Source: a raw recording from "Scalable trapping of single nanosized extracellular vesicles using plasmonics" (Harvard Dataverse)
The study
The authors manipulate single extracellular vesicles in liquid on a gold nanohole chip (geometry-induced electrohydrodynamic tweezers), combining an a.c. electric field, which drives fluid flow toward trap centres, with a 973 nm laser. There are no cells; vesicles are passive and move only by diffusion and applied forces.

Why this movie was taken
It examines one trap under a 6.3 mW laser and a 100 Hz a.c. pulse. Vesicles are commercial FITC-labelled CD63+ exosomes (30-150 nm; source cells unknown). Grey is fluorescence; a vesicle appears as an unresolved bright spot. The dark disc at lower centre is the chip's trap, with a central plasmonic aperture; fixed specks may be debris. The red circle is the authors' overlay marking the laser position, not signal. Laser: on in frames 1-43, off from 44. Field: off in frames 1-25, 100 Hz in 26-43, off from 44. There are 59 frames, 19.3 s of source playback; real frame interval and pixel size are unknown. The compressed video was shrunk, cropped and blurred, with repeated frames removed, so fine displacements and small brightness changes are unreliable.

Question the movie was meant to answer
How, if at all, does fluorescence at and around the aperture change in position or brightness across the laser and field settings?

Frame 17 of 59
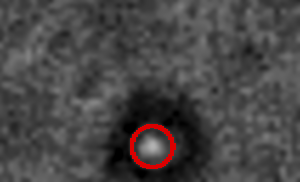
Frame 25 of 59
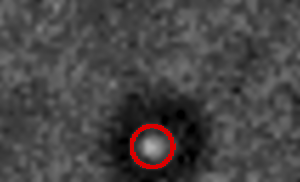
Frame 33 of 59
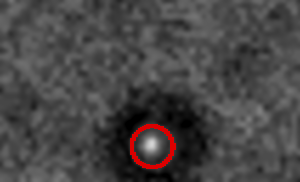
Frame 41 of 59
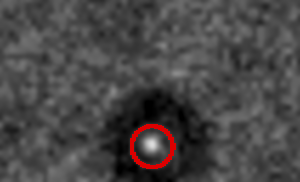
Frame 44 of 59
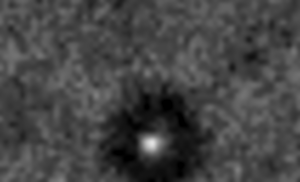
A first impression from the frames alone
The held vesicle is re-seated in one step when the 100 Hz field starts. Seen: the spot is broad and dim at frames 24-25. By frame 27 it is compact, brighter at its peak and slightly displaced, and it stays so. Per the notes, the peak rises about a quarter, width falls about a fifth, the shift is about 3% of the disc diameter, and total signal rises only about 5%, while the disc neither moves nor sharpens. Inference: the same label is redistributed, so capture of an equally bright second vesicle is unlikely. Two mechanisms fit: the vesicle loses freedom to jitter, or it drops axially toward the gold and into focus, which would narrow the spot at nearly constant total light. The axial option needs no change in lateral confinement. Exchange for a similar vesicle within one frame interval is possible but would be a coincidence.

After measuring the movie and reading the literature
Slow field appears to pin a trapped vesicle
In the one vesicle filmed, switching on a 100 Hz field made the laser-held spot shift slightly and become sharper within one frame, and it stayed so after laser and field were switched off, which fits the authors' account of sticking it to the surface.

In the one vesicle filmed, a loosely held fluorescent spot appears to become pinned when 100 Hz is added. The movie was made to show this, and the first reader's step is probably its optical signature. Two tests are missing: no laser-held vesicle is released without 100 Hz, and nothing measures height or adhesion directly.

The step is real (1 of 1). Peak rises from 148 to 192 grey levels, width falls from 20.1 to 17.2 px and the centre moves about 2.9 px, while light within 16 px rises 7%. Vertical position, peak and width change best at frame 26, the first field-on frame; horizontal position does not follow the switch as tightly. Chip texture registers to about 0.1 px and background and sharpness stay flat, so stage motion, refocus or display scaling is unlikely. Blurring, shrinking and frame removal could alter the exact sizes but act alike on all frames; the original encoding was not available.

The most informative frames lie outside the reader's window. From 44 laser and field are both off, yet nothing changes and no trend follows. In Movie 4, with neither laser nor field, 7 of 7 vesicles with no reported 100 Hz left their traps, while 1 laser-held vesicle stayed. Those seven had never been laser-held, so the comparison is not matched.

Re-applying 3.5 kHz to one laser-held vesicle did not brighten it, although the Movie 6 step would have been visible at that scale. The same control is weak for width, and for position it counts against a 100 Hz-specific shift: about 0.4 px of movement remains after chip drift, as much as the Movie 6 shift would give.

The paper states the mechanism: low-frequency field presses the vesicle electrophoretically and van der Waals force holds it, citing Fig. 5b and Movie 6. The movie itself does not test that mechanism.

The reader's view that the same label is redistributed is supported by nearly constant total light, not proved. Less jitter and an axial drop cannot be separated. Centroid jitter halves, but simulated motionless spots explain most of it: 0.6 px against 0.8-0.9 observed. Against a generally loose laser hold, the Movie 4 vesicle under laser alone was narrower and no more jittery than with 3.5 kHz, and its light fell 14%.

What the text I read does not give is the size of the step, or that the spot ends about 2 px from the laser mark after averaging 0.9 px. That is a detail of one vesicle, and I score it low.

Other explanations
1. Lateral confinement (less in-frame blur) versus axial drop into focus: two components of the same pinning, not separable here. The width change needs about 4.4 px s.d. of in-frame blur (inference), far above the 0.5-0.6 px residual motion, so it needs motion fast relative to an unknown exposure. Mixture 50%, mainly axial 30%, mainly lateral 20%.
2. Already stuck before 26, or stuck first and merely shifted by the field. Against: spot moves and narrows at 26. For: no laser-off test without 100 Hz exists. About 4%.
3. 100 Hz flow tightens the hold without adhesion. Against: nothing relaxes after 44. About 4%.
4. Exchange for, or addition of, another vesicle. Against: +7% total light, small shift, timing, no incoming spot seen. About 4%.
5. Refocus, stage shift, display rescaling, cut or encoding. Against: texture registered to about 0.1 px, background and sharpness flat. Original keyframes and removed repeats not inspected. About 3%.

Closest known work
- PMC10412615 (source paper; opened, passages read) is the nearest: same movie, same 100 Hz immobilisation, same proposed mechanism. Left as new: only the size and one-frame timing of the optical change and the small shift, in one vesicle.
- PMC13002945 (interferometric electrohydrodynamic tweezers; opened, searched for immobilisation and electrophoresis terms): related electrohydrodynamic trapping of EVs; the passages returned stress work without surface immobilisation and show no low-frequency pinning step.
- PMC3231992 (gold nanoparticle electrodeposition on silicon; not opened, abstract only): field-driven deposition on a surface, but uniform field, gold particles and final density by SEM, not one tracked vesicle.

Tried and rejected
- Free two-dimensional Gaussian fits were unstable in dim laser-only frames (integrals up to 163,000); replaced by centroid plus radial profile.
- A check's Movie 4/5 spot fit used the wrong centre (y 257, not 225) and is discarded; its per-trap table is replaced by the per-trap count in a check.
- Halved centroid jitter as proof of immobilisation: largely rejected.
- Disc-edge fits differ by 0.1-0.4 px between epochs, too little to explain 2.9 px.
- Movie 4 as a width control: too weak at its sampling (expected -0.22 px, per-frame s.d. 0.16-0.30); kept for brightness only.
- Six further searches found no closer description.

